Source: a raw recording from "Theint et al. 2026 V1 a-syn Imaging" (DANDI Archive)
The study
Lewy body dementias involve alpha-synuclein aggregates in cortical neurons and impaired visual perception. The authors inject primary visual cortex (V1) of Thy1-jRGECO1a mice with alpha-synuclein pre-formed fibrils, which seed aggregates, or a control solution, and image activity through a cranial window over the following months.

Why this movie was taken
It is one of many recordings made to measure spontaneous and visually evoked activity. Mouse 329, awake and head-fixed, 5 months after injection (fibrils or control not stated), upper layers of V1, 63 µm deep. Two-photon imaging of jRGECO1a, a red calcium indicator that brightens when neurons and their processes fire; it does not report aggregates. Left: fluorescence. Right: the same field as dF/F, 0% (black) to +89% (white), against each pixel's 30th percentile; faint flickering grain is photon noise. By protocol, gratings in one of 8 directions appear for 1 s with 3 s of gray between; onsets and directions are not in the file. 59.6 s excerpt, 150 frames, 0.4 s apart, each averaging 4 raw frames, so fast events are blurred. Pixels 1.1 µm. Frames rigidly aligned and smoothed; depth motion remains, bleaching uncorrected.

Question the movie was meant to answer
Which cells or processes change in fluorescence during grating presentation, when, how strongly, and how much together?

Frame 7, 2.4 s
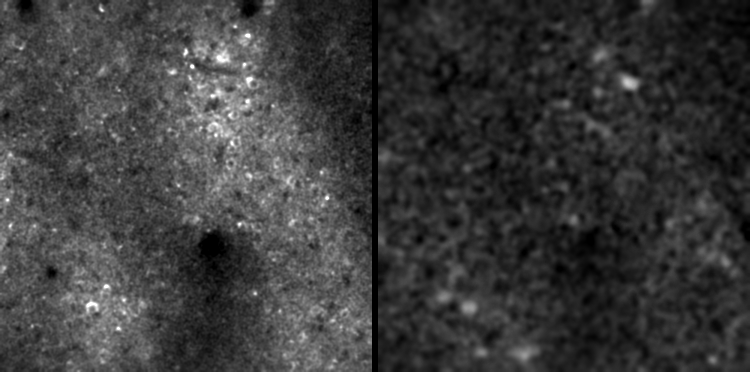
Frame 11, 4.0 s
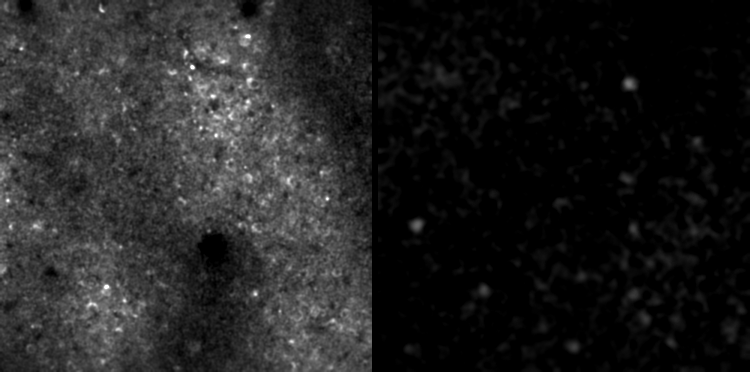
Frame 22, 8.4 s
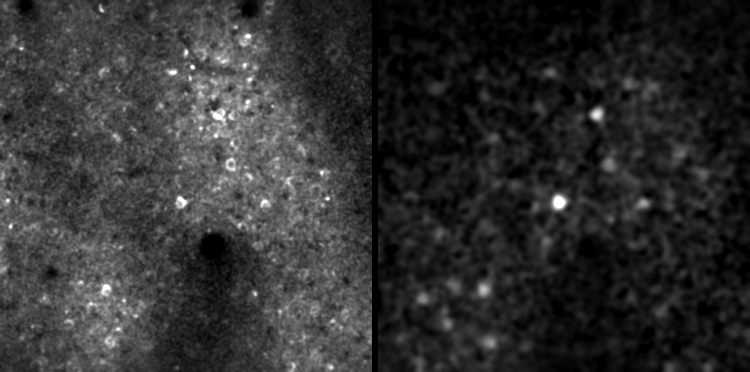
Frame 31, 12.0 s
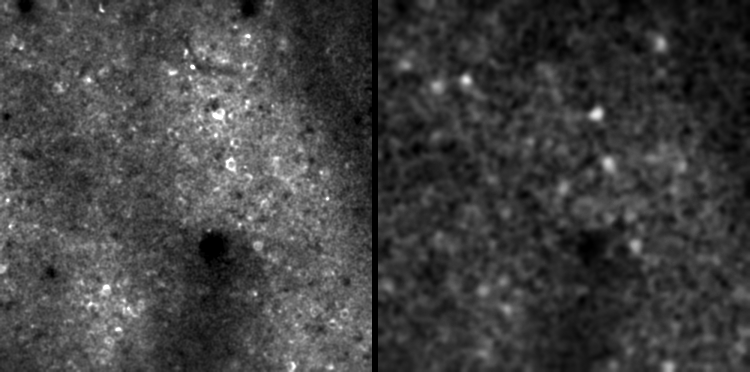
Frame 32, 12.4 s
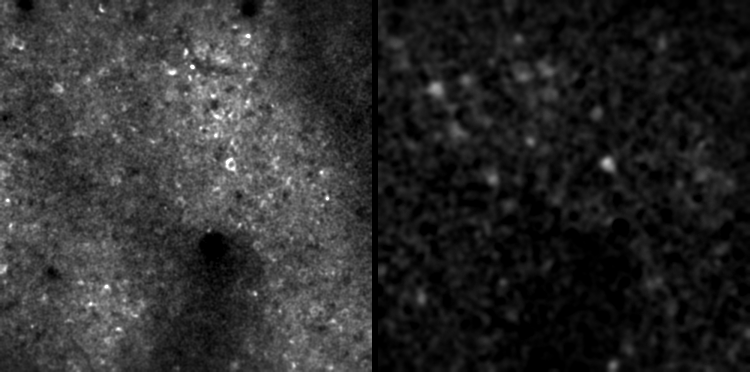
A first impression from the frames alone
The most active neuron is silent during the large neuropil rises and fires mostly when the neuropil is low. Seen in frames: at 12.4, 28.8, 50.4, 50.8 and 56.0 s the shoulder cell is a dark gap in raised neuropil, and it is not raised at 2.4, 12.0, 38.4 or 42.4 s. Many of its strong bouts (4.8, 10.0, 18.4, 30.4, 45.6 and 59.6 s) come over dark neuropil. The earlier explanation, a baseline inflated by frequent activity, makes the gap look deeper but does not explain why the cell is quiet in almost every large rise. Inference: it may be weakly or negatively coupled to the population, for example inhibited when shared input arrives, or driven in a different brain state. A modest exception is 27.6 s, when both are raised.

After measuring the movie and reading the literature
Busiest neuron ignores the surrounding tissue's calcium swings
In one minute of imaging, the busiest nerve cell in this patch of mouse visual cortex showed no detectable link to the activity around it: it was usually quiet in the largest surges but just as quiet in the deepest lulls, so it looks uncoupled rather than opposed.

First, what could not be tested or came out against the claim. The finding needs the full session, running and pupil records and stimulus times; none is available. Its central negative relation is absent. Of 14 bouts of the shoulder cell, only 4 peak while neuropil is below its median. The cell is dimmest in the lowest neuropil quintile (125.7), brightest in the middle (about 150) and intermediate at the top (136.1). Correlation is near zero: 0.08 and 0.05 with global and local neuropil, and -0.03 after standard correction, 95% interval -0.18 to 0.20. The reader's frames were a selected sample.

What stands: a ring-shaped soma, the most active of 126 regions, is quiet at nearly all listed rises, where neuropil averages the 93rd percentile and the cell the 35th. Around 11 neuropil surges it is active at 2, against 4.8 expected, p 0.040; the five other ways of counting surges give 0.081 to 0.40. Eight frame-based cut-offs give 0.027 to 0.18, one below 0.05. So quiet in surges is seen, but stronger-than-chance silence is not established. Raw fluorescence there equals the cell's usual quiet level; no inhibition is seen.

I read it as a soloist, a neuron whose activity does not track the shared signal. Such regions are common: 32 of 126 here are indistinguishable from zero coupling and none is significantly negative. Its lowest rank disappears with full neuropil subtraction (14th of 126), partly because bright cells carry less contamination (inference). In 1 of 5 other movies the most active region is similarly uncoupled; one is weak, two ordinary, one unreadable.

Could processing have produced it? Averaging four raw frames blurs fast events and can hide sub-second coupling; the 30th-percentile baseline exaggerates the dark gap; clipping flattens bouts, and never-clipped pixels give r 0.17. Depth motion matters more: focus falls as neuropil rises, and in the 112 best-focus frames r rises to 0.26 raw, 0.14 corrected. Weak ordinary coupling therefore remains possible. A 60 s excerpt holds only about ten surges.

A side clue, that the cell's rhythm lies near the four-second grating cycle (0.242 Hz), is unproven: p 0.044 at 4.0 s but 0.44 for a free period.

The nearest paper opened, on mouse V1 coupling by cell type, with two others, already describes such diversity. The source paper could not be opened, and treatment is unknown, so nothing here bears on fibrils. One ordinary example; scored low.

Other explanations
1. Suppression, or a different brain state, during large surges: about 0.1. For: 2 of 11 surges against 4.8 expected, p 0.040; top-15 frames p 0.027; lowest z of the 30 most active ROIs at every coefficient. Against: the other 5 event tests and 7 frame cut-offs are not below 0.05; equally quiet in troughs; no fall below the quiet floor. Running and pupil records, which it needs, are not available.
2. The cell follows the grating clock while the large surges do not: about 0.1 as main cause. For: spectral peak 0.242 Hz near the 0.25 Hz trial rate; 4.0 s amplitude p 0.044 against AR(2) surrogates; other locked ROIs peak at about 3.2-3.4 s modulo 4, where this cell also peaks; neuropil here has no 4 s rhythm (amplitude 0.06; 0.12-0.35 elsewhere). Against: free-period test p 0.44, best period 4.1 s. Onsets are missing.
3. Weak ordinary positive coupling hidden by depth motion and few events: about 0.1. For: best-focus r 0.26 raw, unclipped-pixel r 0.17, upper CI 0.33 raw. Against: partial r given focus 0.09; corrected CI ends at 0.20, below the field median 0.33.
4. Display baseline or clipping alone: about 0.05. The 30th-percentile baseline deepens the dark gap, but raw fluorescence confirms quiet.

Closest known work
Nearest opened: PMC6557841 (passages): mouse V1 L2/3 two-photon, awake; coupling depends on cell type, it cites pyramidal soloists and finds an uncorrelated SST subgroup. Same area, method and phenomenon; differs in indicator and in knowing the cell type.
PMC13171287 (passages): macaque V1/V4; population coupling is a continuum from soloists to choristers, and soloists align less with ON-OFF states. Same phenomenon; differs in species, spikes and attention task.
PMC7224697 (passages): Allen mouse visual cortex dF/F, broad coupling distribution over 15,281 neurons. Same phenomenon at scale.
PMC5519560 (passages): mouse V1 gratings; neuropil is coherent over at least 200 um and more reliable than somata. Differs: average cell-to-neuropil correlation is positive.
PMC8643497 (passages): striatal fibril seeding, S1 two-photon; pairwise correlation raised during whisking. Same disease-model class; no single uncoupled cell in the passages read.
PMC6181368 (passages): Thy1-jRGECO1a expression mainly in pyramidal neurons.
PMC4449271, Okun 2015 (could not be opened): the original, known here through citations.
Left as new: nothing beyond one more example, in which the uncoupled cell is also the busiest in its field.

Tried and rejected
Negative correlation over the clip: absent. Lagged inhibition or rebound: within chance; decay-corrected activity is weakly positive at lag 0, 0.10-0.22. Preferential firing at low neuropil: reversed, 4 of 14 bouts below the median. Suppression below resting level: none. Duplicated frames: none. Uniqueness of low coupling: lost with full subtraction, and 32 of 126 ROIs are indistinguishable from zero even at 0.7. Grating locking: suggestive only. Positive control: the same top-neuropil test flags 55 of 126 ROIs as raised and 2 as lowered. Two scripts failed part-way and their missing parts were rerun. The bout count is 15 in the first ROI and 14 in the second.

